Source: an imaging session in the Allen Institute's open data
# Somatostatin cells in visual cortex respond to a few shots of a film, and the favoured shots differ with depth

A mouse watched the same 81-second film twenty times in a row. For most of each showing, the somatostatin interneurons in its primary visual cortex were quiet. Then, 42 seconds in, came a shot lasting about two seconds, and nearly every responsive cell in the upper cortex joined one burst of activity. Cells of the same class, 200 µm deeper, responded more to the next shot.

The burst was weak on the first showing and at full strength on the second. From then on the population was about twice as active as it was during clips shown only once, and it fell back as soon as the repetition stopped. Responses had begun to recover before the first showing ended, however, just as the mouse grew restless, so the rise need not reflect memory of the film. In this mouse, the activity of these inhibitory cells depended on the shot, on the cell's position and on what the animal was doing.

## The cells and the experiment

Somatostatin (Sst) cells inhibit the dendrites of pyramidal neurons, the main excitatory cells of cortex. Other work has shown what recruits them. The synapses that excite them strengthen during a train of spikes, so sustained input works far better than brief input (Silberberg and Markram, 2007). In upper visual cortex they pool excitation sideways and prefer large stimuli (Adesnik et al., 2012). They need high contrast, and they exchange inhibition with a second interneuron class, the VIP cells (Millman et al., 2020).

Here the Sst cells of a 12-week-old male mouse carried the calcium indicator GCaMP6f. They were imaged about 9.5 times a second in eight stacked planes, each 400 µm wide, from 62 to 392 µm deep. This was the opening stage of a learning study, and the mouse had no task. For 76 minutes it saw 55 clips once each, with the twenty showings of the repeated film in the middle. It hardly ran, but it shuffled the wheel back and forth for 16% of the time.

The pictures themselves were not available. A little screen light reached the detector, however, and gave a record of brightness and of the cuts between shots. That light is excluded from the cell signals described here.

Of 67 distinct cell bodies, 47 followed the repeated film reliably enough to describe. Their responses on two single showings had a median correlation of 0.24, and the best cell reached 0.76. They comprise 20 upper cells (62–150 µm), 15 middle cells (200–250 µm) and 12 much dimmer deep cells (300–392 µm). A cell counts as "active" when its calcium signal is more than four noise standard deviations above baseline, so a quiet cell may still be spiking sparsely or steadily.

## One shot recruits the upper cells together

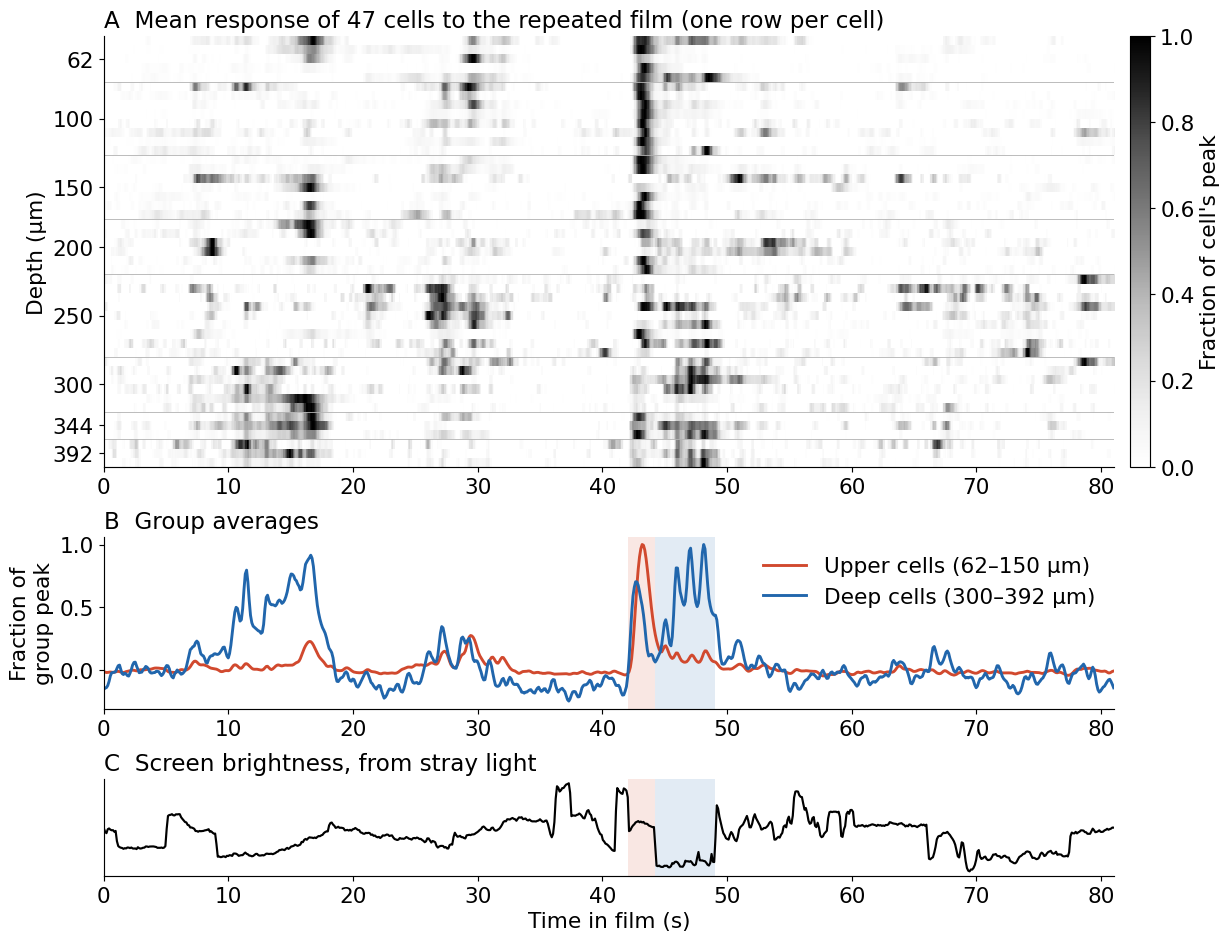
Individual Sst cells were selective. The median cell stayed above half of its peak response for only 2.1 of the film's 81 seconds. Clear calcium events came about once a minute during the repeated film, and the larger ones lasted about 0.75 s at half height. Three bright cells outside the reliable group were sparser still. Each gave only 6 to 15 large events in the whole session, the biggest exceeding five times its resting brightness.

Selective cells could divide a film among themselves, each taking its own moment. The upper cells mostly took the same one. Nineteen of the 20 responded to the shot running from 42.0 to 44.2 s (red band), and for 13 it was the best moment of the film. On a typical showing, 80% of them were active at once. This shot filled under 3% of the film and held 31% of their active time. By contrast, between 54 and 77 s the 47 cells were active only 0.5% of the time.

A cut or a change in brightness was not enough to cause such a burst. The once-shown clips contained 339 abrupt brightness steps. The upper cells' average response to them was about 2% of the burst, and only three steps were followed by a response half its size. In those 49 minutes, half or more of the upper cells were active together on just 12 occasions. Movement did not cause the burst either, since the wheel was still throughout it on 14 of the 20 showings.

The likely mechanism is pooling with a high threshold. Neighbouring Sst cells draw on overlapping sets of pyramidal cells, so a scene that drives those sets strongly and for long enough should recruit them all. A reasonable guess is that this shot held a large, high-contrast moving pattern.

## Deep cells weight the film differently

Preference for the burst shot faded with depth. It was the best moment for 13 of 20 upper cells, 3 of 15 middle cells and 1 of 12 deep cells (upper against deep, p = 0.003). Nine deep cells did respond to it, but modestly.

The deep cells were driven through the dark five-second shot that followed (blue band), in pulses about a second apart. Nine of the 12 responded more to this shot than to the burst shot, against 1 of the 20 upper cells. The mouse moved about twice as much in this shot as in the rest of the film, but the preference held on the nine showings when it sat still. Deep cells were also active through a long stretch from about 10 to 18 s. Overall, they stayed above half their peak for a median of 3.3 s of the film, against 1.4 s for upper cells.

Average responses correlated at 0.48 between two upper cells and 0.40 between two deep cells, but only 0.23 across the groups. The upper cells' likeness rested heavily on the burst, however. Without those three seconds it fell to 0.24, about the same as their likeness to deep cells, while the deep cells stayed at 0.40. The upper cells are thus a varied group that one shot unites, whereas the deep cells agree across much of the film.

Different sources of excitation probably explain the split. In the whisker region of cortex, separate Sst subtypes connect with the excitatory cells of different layers (Naka et al., 2019). Here the upper cells probably lie in layer 2/3, and the deep cells in layer 4 or upper layer 5. Depth alone cannot say whether they are different subtypes or similar cells with different inputs.

## Activity doubles during the repeated film, after a weak start

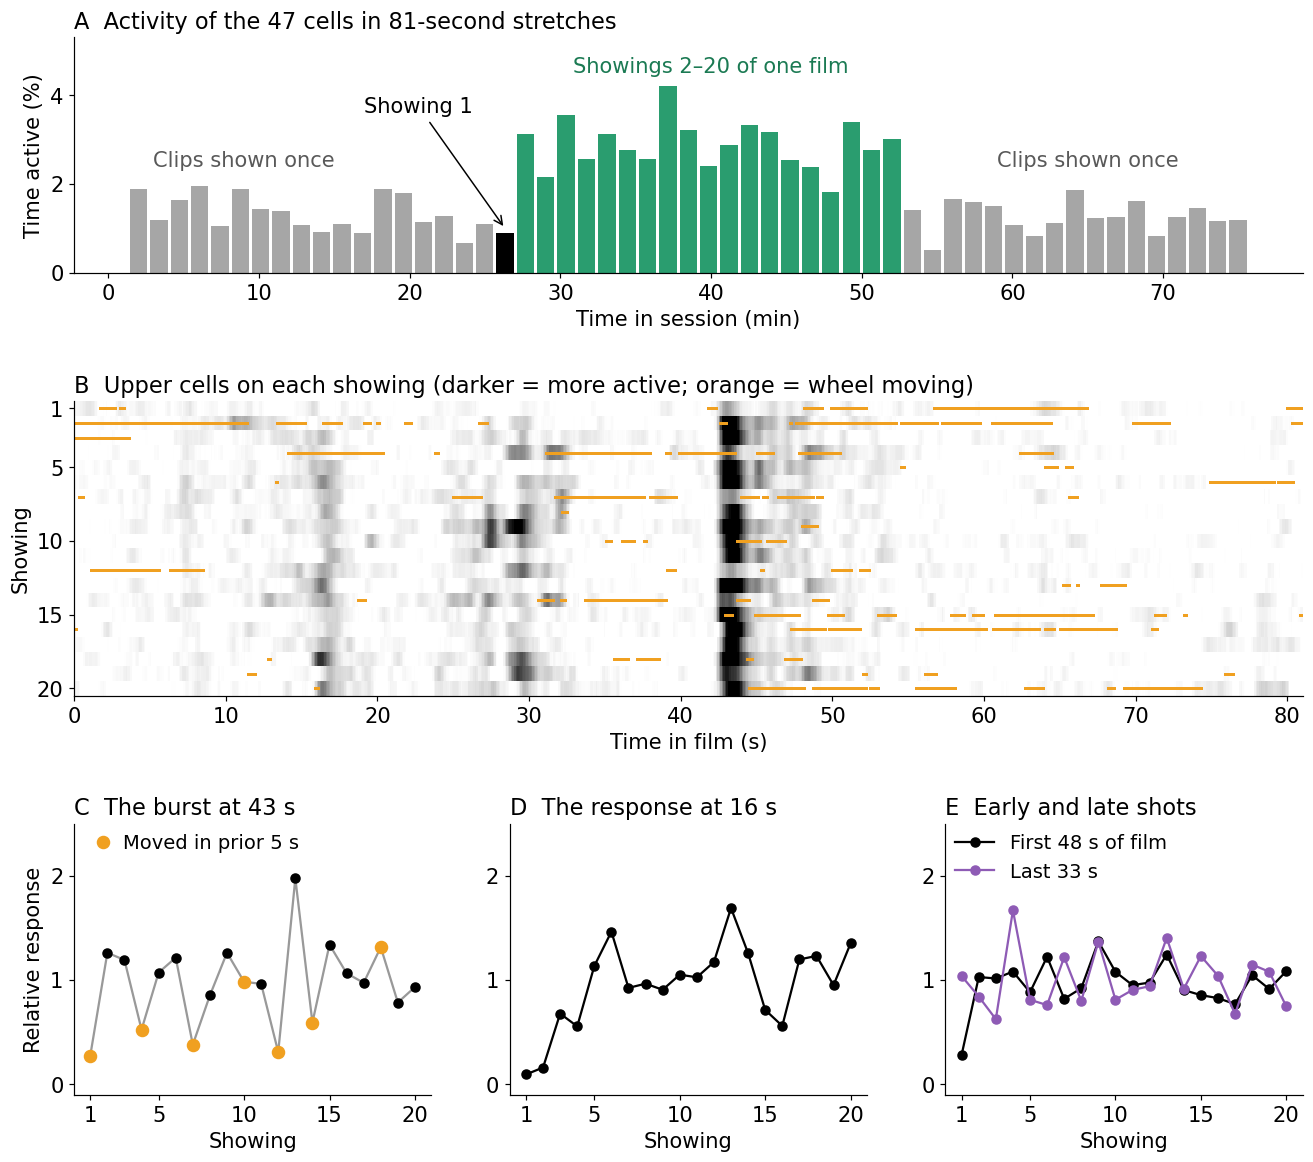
During the once-shown clips, the cells were active 1.4% of the time before the repeated film and 1.2% after it. During showings 2 to 20 they were active 2.9% of the time, and 44 of the 47 cells shared the increase. Eighteen of those 19 showings exceeded all 35 equally long stretches of once-shown clips. The gap remained when the mouse was still (2.8% against 1.0%), and when all 67 cells were counted regardless of reliability (2.1% against 1.0%). The cells' resting brightness drifted and was about 15% higher during the repeated block, but slow drift cannot easily produce the abrupt steps at its two ends.

The repeated film may simply have been a better stimulus, but that cannot be the whole story. On the first showing, with identical pictures, the cells were active only 0.9% of the time. The median cell gave 35% of its later response, and for 23 of the 47 cells this was the weakest of all twenty showings, where chance would give two or three. On the second showing the median response was already 107% of the later average. Overall activity showed no further trend.

The recovery did not wait for the film to repeat (panel E). For the first 48 s of the first showing, the mouse moved only 4% of the time and responses were 28% of their later size. Then it began to fidget, moving for 45% of the remaining time. The smaller responses in those last 33 s were already at full size, although these shots too were being shown for the first time. Among 23 cells that responded in both parts of the film, the median rose from 23% to 92% of its later response.

One response did grow over several showings. Sixteen cells responded to a moment near 16 s (panel D). On the first two showings that response was only 11% of its size in the last ten. It reached about half on the third showing and full size by the sixth. Yet the same cells gave a full burst at 43 s on the second showing. A single change in excitability would not do this, although the mouse was also fidgeting near 16 s on that showing.

Two explanations remain open. One is arousal: a drowsy mouse woke partway through the first showing of an unusually effective film. Activity was also low in the minutes before, and the second showing was the most restless of the twenty. The drop after the block would then reflect the change of content. Stillness alone did not weaken responses on later showings, and no pupil measurement was available to show whether the mouse was drowsy.

The other is familiarity, which is known to recruit Sst cells. In layer 4 of visual cortex, their activity grows over days of viewing one grating and is lower for a new one (Hayden et al., 2021). New scenes might excite VIP cells, which hold Sst cells down until the novelty has passed. That guess suits the growing response at 16 s, but not the full responses late in the first showing.

## Fidgeting favours the deep cells

Small movements went with more Sst activity, especially at depth. During the once-shown clips, deep cells were active 4.9 times as often when the wheel moved as when it was still. For upper cells the factor was 1.9. Across 49 movement onsets, deep cells rose clearly (p < 0.001), upper cells did not (p = 0.1), and middle cells dipped slightly, perhaps because the tissue shifted.

The upper cells' burst went the other way. Its size varied more than sixfold across showings 2 to 20, and on two of them it was nearly as weak as on the first. On the six of these showings when the mouse had moved in the preceding five seconds, it averaged 40% smaller (orange points in panel C above; p = 0.046), and 17 of the 20 cells shared the reduction. Their resting brightness just before the shot was unchanged, so they had not slipped out of focus. On those same showings the mouse also moved during the dark shot, and the deep cells' response to it was about 50% larger. The smaller burst is only a lead, since two of the six bursts were normal and the result depends on how slight a movement counts. A barely detectable twitch also preceded the weak burst on the first showing, though it cannot explain the missing responses earlier in that showing.

Other work finds that the effect of running on Sst cells depends on the stimulus, and that it increases their responses to large patterns (Dipoppa et al., 2018). The smaller burst after fidgeting does not fit that simple expectation. Arousal may both excite Sst cells and recruit the VIP cells that inhibit them, with the balance differing by depth. A shift of gaze after moving could also weaken the burst.

## The burst is slow and has a fixed order

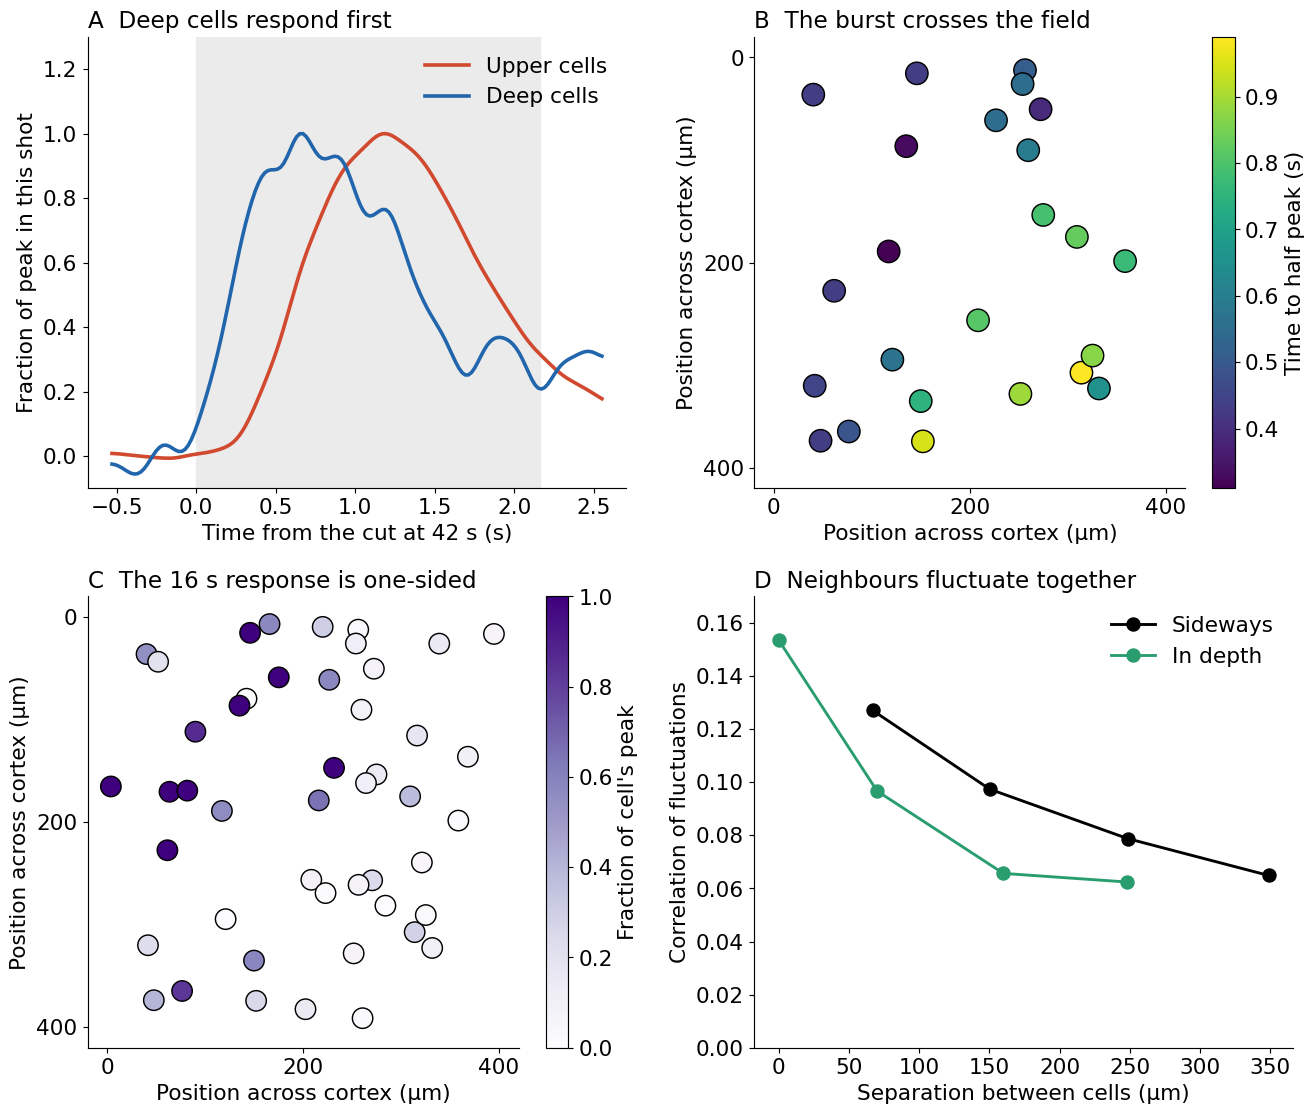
After the cut that opened the burst shot, deep cells reached half of their peak in about 0.2 s. Upper cells took 0.6 s and peaked at 1.2 s. The deep cells' lead was 0.4 s (95% interval 0.24–0.56 s). The upper response was already declining well before the shot ended.

The 24 cells that responded strongly reached half their peak between 0.3 and 1.0 s after the cut. Their order was nearly the same on odd and even showings (rank correlation 0.91) and was unrelated to response size. It followed position across the cortex, which accounted for 65% of the variance in timing. Recruitment moved diagonally across the field, with a delay of about 0.16 s for every 100 µm. The deep cells lay mostly on the early side, which accounts for 0.1 to 0.2 s of their lead.

The spread is about 0.6 mm per second, far slower than conduction along axons. Its order belonged to this shot, and did not generally recur in 17 episodes of joint activity during the once-shown clips (median rank correlation −0.04). Because visual cortex holds a map of the visual field, the most likely cause is something moving across the screen and entering one cell's field of view after another. The remaining lag of upper behind deep cells would fit excitation that must build up through strengthening synapses. The two groups might instead respond to different things within the shot.

## Neighbours share scenes and fluctuations

Other responses were also local. The moment near 16 s drove 13 of the 19 cells in one half of the field to more than half their peak, but only 3 of the 28 cells in the other half (panel C). The responding cells lay in six of the eight planes, so this territory ran vertically through the cortex. Outside the burst, the correlation between two cells' average responses fell from 0.28 at sideways separations under 100 µm to 0.13 beyond 300 µm.

Cells also shared their fluctuations from one showing to the next, though weakly (panel D). This correlation fell from 0.13 to 0.06 over the same sideways distances. It fell from 0.15 within a plane to 0.06 at depth separations of 200 µm or more. The sideways decline held for pairs in different planes, which argues against light spilling between adjacent cells. A similar decline appeared during the once-shown clips.

The visual map and shared local excitation are the probable causes. Although Sst cells pool their input, the pooling is not broad enough to make a 400 µm patch act as one unit.

## One labelled cell looks like a pyramidal neuron

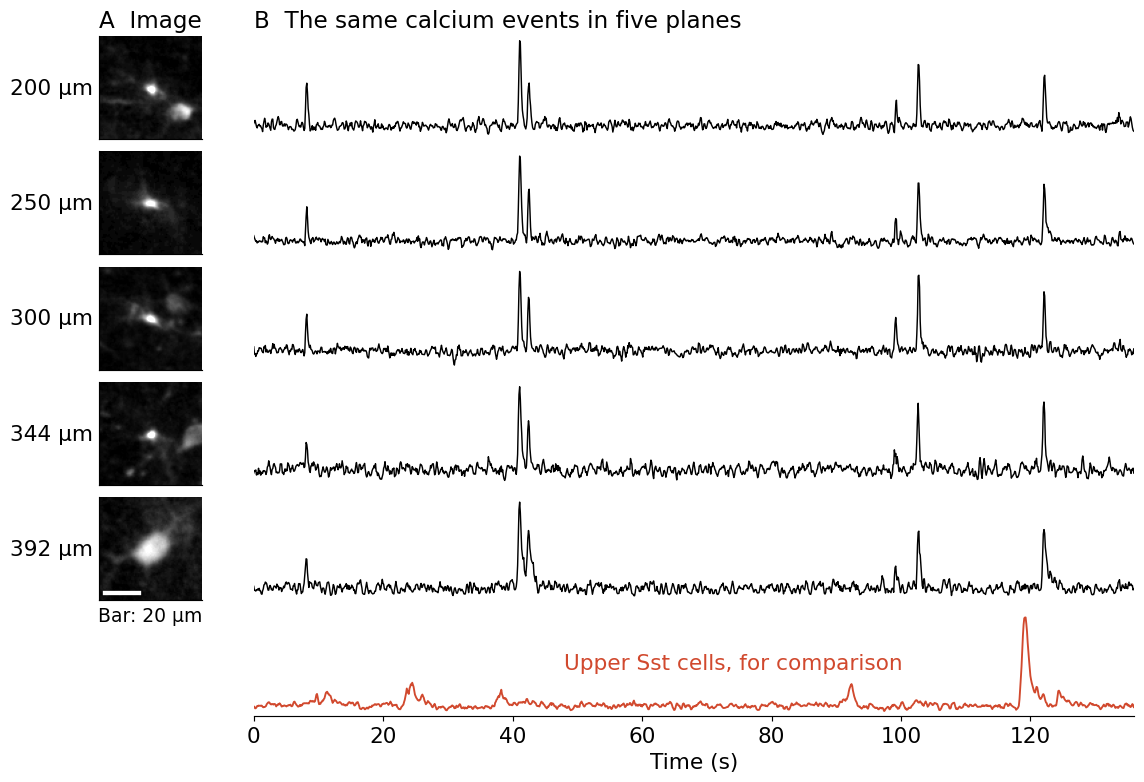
Five bright spots in five planes turned out to be one neuron. Its body lay at 392 µm and was about 23 µm across, against a median of 15 µm for the other cells. A single thick trunk rose from it through the planes above and could be followed in the images up to 62 µm. This is the form of a layer 5 pyramidal cell with its apical dendrite, and it is not among the 67 cells counted above. The mouse line is known to label some unintended cells, including fast-spiking interneurons in cortex (Hu et al., 2013), and Sst driver lines can label hippocampal pyramidal cells (Müller-Komorowska et al., 2020).

Body and trunk acted as one. All 41 large events in the cell body appeared at all four measured levels of the trunk, up to about 190 µm above it. Conversely, 42 of the 44 large events at the highest measured level appeared in the body. They lasted about 0.4 s, roughly half as long as the Sst events. Bursts of spikes travelling back up the dendrite would produce this coupling.

The cell fired mainly near 11 and 46 s, when the deep Sst cells were also active. It gave no large event during the upper cells' burst, but chance would give only about one, so this is no sign of inhibition. Counting smaller events too, it fired more during showings 2 to 20 than during once-shown clips, at 2.0 against 0.3 events a minute. If it is excitatory, then the repeated film's advantage was not confined to inhibitory cells, and the Sst cells may have inherited part of it from their inputs.

## What this adds up to

In this one mouse, large Sst responses were rare, shared among neighbours and tied to particular shots. Upper and deep cells differed in which shots mattered and in how much movement counted. In the one shot that united the upper cells, position across the cortex set their order. If these calcium signals reflect the release of inhibitory transmitter, pyramidal dendrites in the upper cortex receive their strongest Sst inhibition in occasional pulses about a second long. Whether familiarity or arousal strengthened those pulses needs a test with several new films, each repeated, while the pupil is watched.

